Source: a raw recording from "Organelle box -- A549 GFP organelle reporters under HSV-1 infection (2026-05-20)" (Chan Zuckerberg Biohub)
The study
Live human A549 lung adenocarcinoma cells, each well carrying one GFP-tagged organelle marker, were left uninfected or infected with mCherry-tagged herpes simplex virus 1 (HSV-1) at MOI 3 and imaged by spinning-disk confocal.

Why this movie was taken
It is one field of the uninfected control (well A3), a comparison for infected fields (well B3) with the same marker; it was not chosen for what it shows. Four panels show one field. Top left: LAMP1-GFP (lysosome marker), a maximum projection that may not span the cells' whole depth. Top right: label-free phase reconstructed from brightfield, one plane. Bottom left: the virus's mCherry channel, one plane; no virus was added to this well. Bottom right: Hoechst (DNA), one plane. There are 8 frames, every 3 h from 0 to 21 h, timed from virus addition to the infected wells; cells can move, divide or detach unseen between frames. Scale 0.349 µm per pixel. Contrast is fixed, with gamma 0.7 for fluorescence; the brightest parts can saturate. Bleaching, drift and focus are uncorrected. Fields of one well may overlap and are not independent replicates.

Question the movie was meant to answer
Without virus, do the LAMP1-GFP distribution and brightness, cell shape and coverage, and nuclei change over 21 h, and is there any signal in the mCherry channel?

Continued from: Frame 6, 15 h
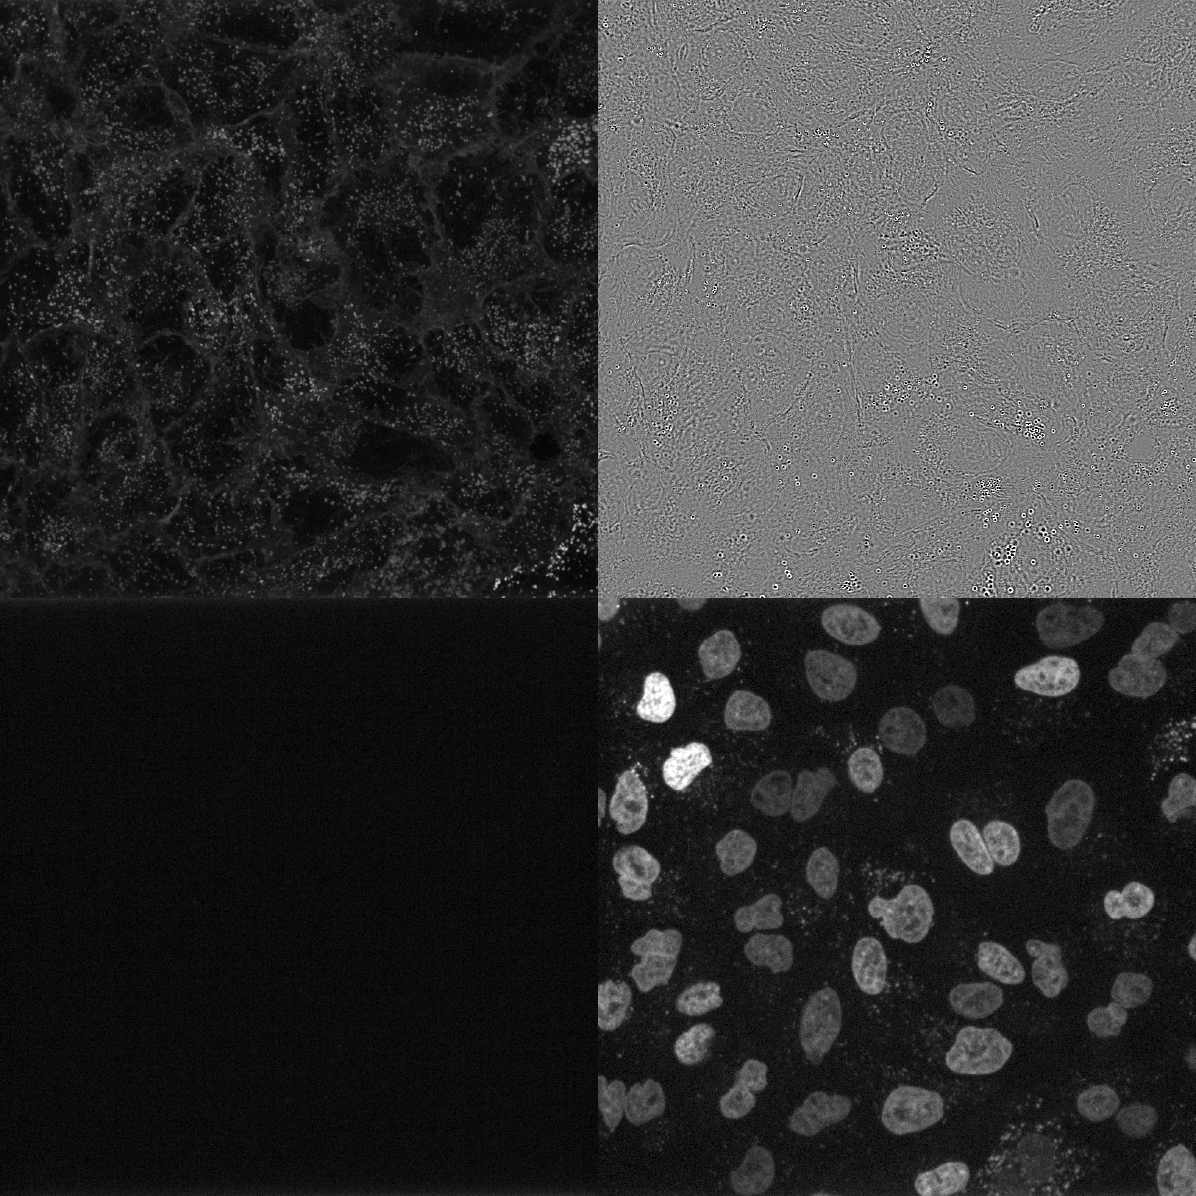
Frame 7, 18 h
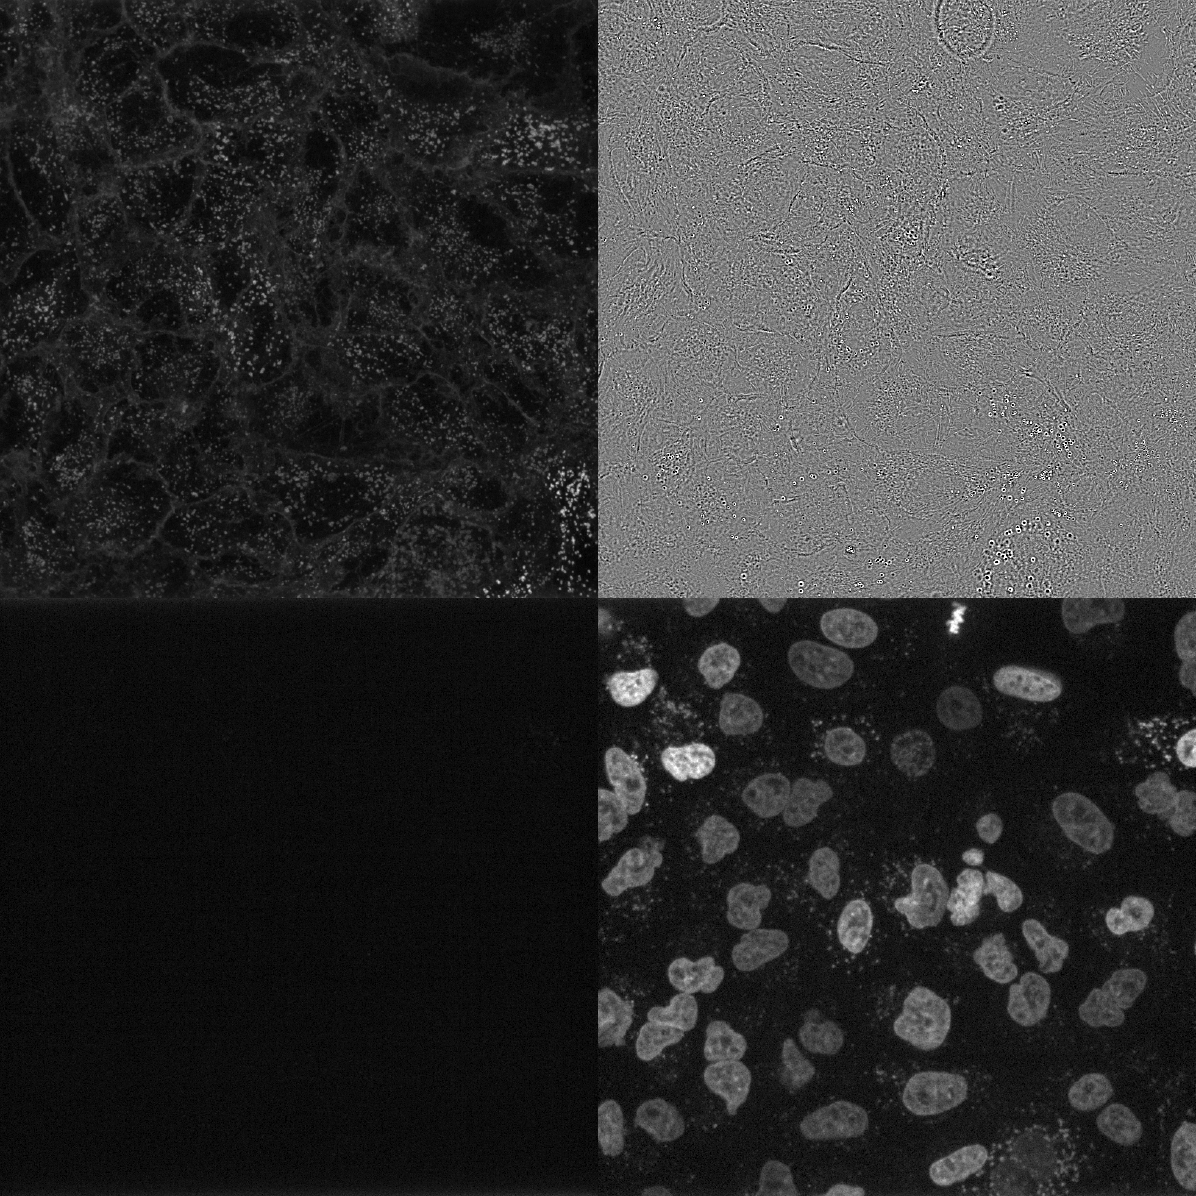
The uninfected cells are still dividing now that the sheet looks closed. One cell at the field's edge has rounded up around a compact, jagged chromatin bar, probably a metaphase plate seen nearly edge-on, so the absence of mitotic figures at 15 h was no lasting arrest. Low in the sheet, two smaller nuclei lie where one elongated nucleus was, probably an unseen division. The last small round hole has filled, probably by neighbours spreading.

Not every division may be faithful. Two smooth, touching nuclei have given way to two irregular nuclei and two smaller bodies nearby, one of them compact and bright. A binucleate cell could produce this by multipolar mitosis, as known when extra centrosomes are present, but refractile granules beside the bodies keep nuclear fragmentation or a dying cell possible.

Hoechst specks are clearer beside several nuclei, perhaps from more dye in lysosomes or a focal shift. LAMP1 remains punctate, with borders still outlined and no general loss; mCherry shows no cell-associated signal.

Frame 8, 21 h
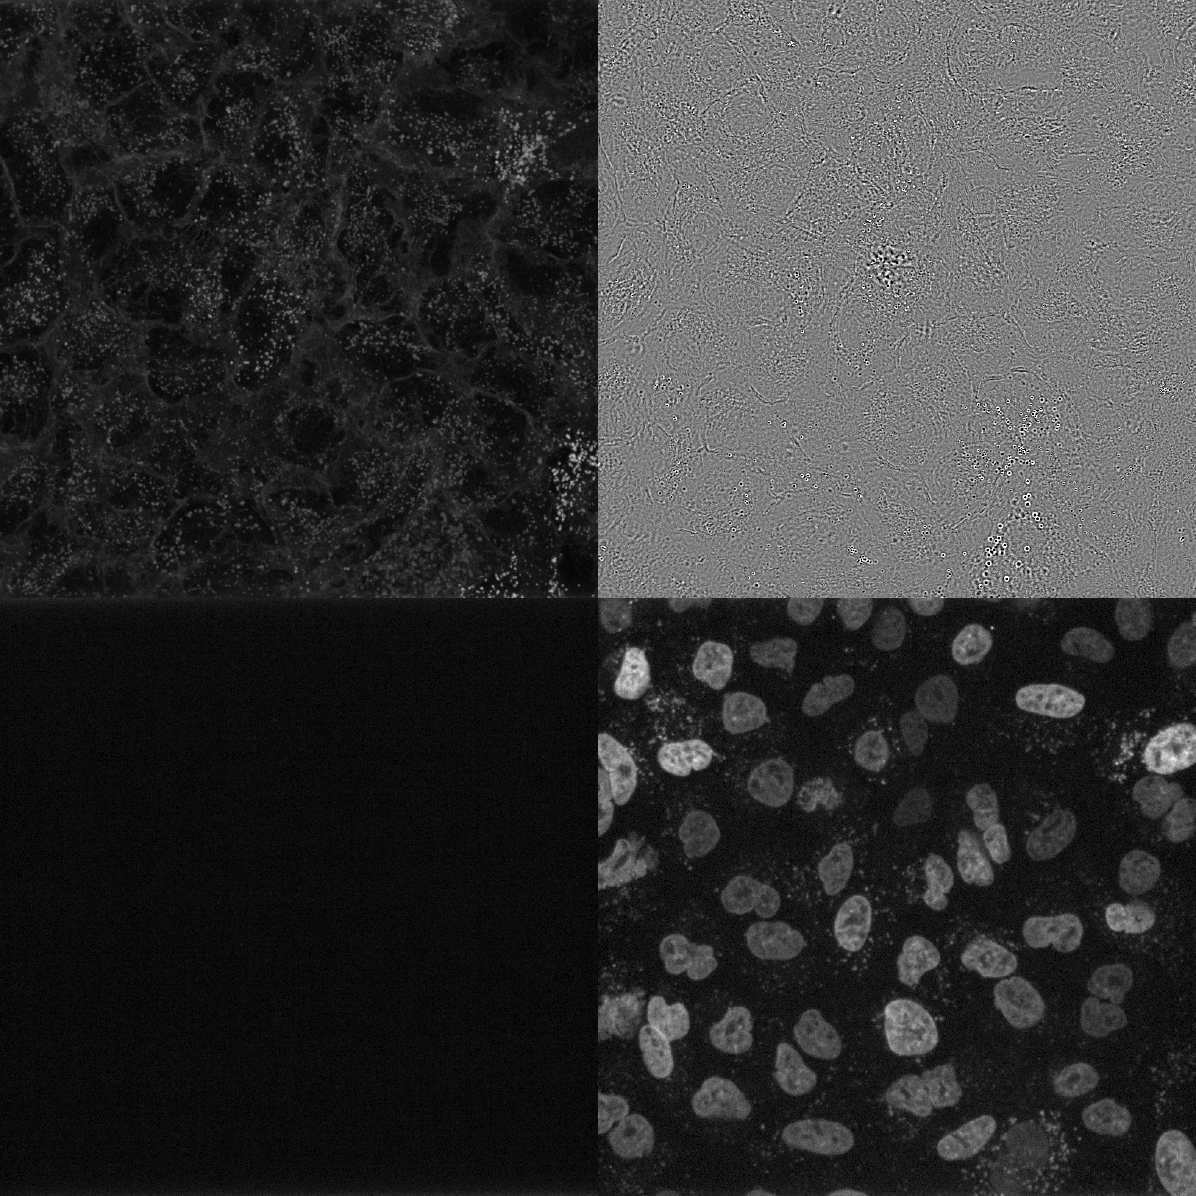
The uninfected cells are still dividing at 21 h under an apparently closed sheet. The rounded metaphase cell at the edge has respread, leaving a round interphase nucleus nearby; its sister may lie at or beyond the field edge. Farther in, a dim, speckled nucleus, possibly in unrecognised prophase at 18 h, has given way to two dim nuclei about 26 µm apart, fitting daughters. One of two formerly touching nuclei now has ragged, granular chromatin, probably late prophase or prometaphase, though early death is possible.

In the suspected multipolar group, three interphase nuclei remain beside a separate lobed one. The smallest is two-lobed with a line across it, so it may be the two small bodies pressed together; abnormal mitosis stays plausible but unproven. A clump of refractile granules in the sheet matches no compact chromatin and may be debris.

Over 21 h, cells closed the gaps and multiplied. LAMP1 stayed punctate and variable between cells, with as many puncta per covered area and no collapse toward the nucleus, but the typical punctum dimmed by about a quarter. mCherry showed no cell-associated signal throughout.

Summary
These A549 cells form an epithelial sheet that closes its gaps by migration and spreading and fills further by division. Cell-free area fell from about 19% at 0 h to 10% at 3 h and 2% at 6 h, when one main opening remained; it had closed by 9 h. The smaller holes filled by about 18 h. Single cells carried their nuclei about 36 to 44 µm in 3 h into free space.

Division continued under nearly full cover. A metaphase plate and a probable prophase at 12 h had been replaced by nuclear pairs at 15 h, and another likely metaphase followed at 18 h. Nuclei rose from roughly 35 to about 65, including those cut by the field edge. Arrivals from outside probably added to the divisions. Many nuclei were smaller and closer together by 21 h.

LAMP1-GFP marked late endosomes and lysosomes, which motors are known to distribute along microtubules. They stayed punctate and varied between cells. The puncta dimmed gradually from 3 h onward, while faint LAMP1 increasingly outlined cell borders.

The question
The movie answers this partly. Cover and nuclei clearly changed without virus: gaps closed (0, 6 and 12 h), spread free-edged cells became packed neighbours, and nuclei multiplied (0 versus 21 h), with mitotic rounding at 12 h.

LAMP1 stayed punctate, with no common collapse toward the nucleus and a steady number of puncta per covered area. Dense clusters became less prominent inside the sheet and border outlines clearer. The typical punctum was about 28% dimmer at 21 h than at 0 h, although some cells at the margin stayed bright; mean LAMP1 over covered area fell only about 9%. A second uninfected field showed nearly the same punctum dimming although its gaps closed later. Bleaching, focus, height missed by the projection, dilution by growth or lower expression cannot be separated here.

No cell-associated mCherry signal appeared in any frame, whereas an infected field became clearly positive. These fields share one well, so they are not independent replicates.

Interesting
1. A touching nuclear pair stayed together from 0 to 15 h, then gave way to several unequal nuclei by 21 h. A binucleate cell may have divided by multipolar mitosis. Confidence is low to moderate, since fragmentation or neighbouring nuclei could look similar. Another pair, probably born in the 6 h mitosis, stayed touching from 9 to 21 h, so failed cytokinesis may make new binucleate cells. Imaging every few minutes with labelled histone, centrosomes and membrane would test this.

2. One cell low in the sheet kept a dim, possibly double nucleus, Hoechst specks and refractile droplets throughout, with no recognised division. It could be a lipid-storing or senescent cell. Its persistence is fairly certain, its state is a guess, and the dimness may reflect focus. Lipid dye, EdU and senescence-associated β-galactosidase could distinguish these.

3. Hoechst brightness differed strongly between nuclei, and both probable daughters of the brightest nucleus were bright at 15 h. This may reflect DNA content or dye efflux: A549 cells include a low-Hoechst side population with more ABCG2 transcript (PMC2234429). Confidence is moderate for the difference and low for the cause. DNA-content measurement after fixation and ABCG2 inhibition would help.

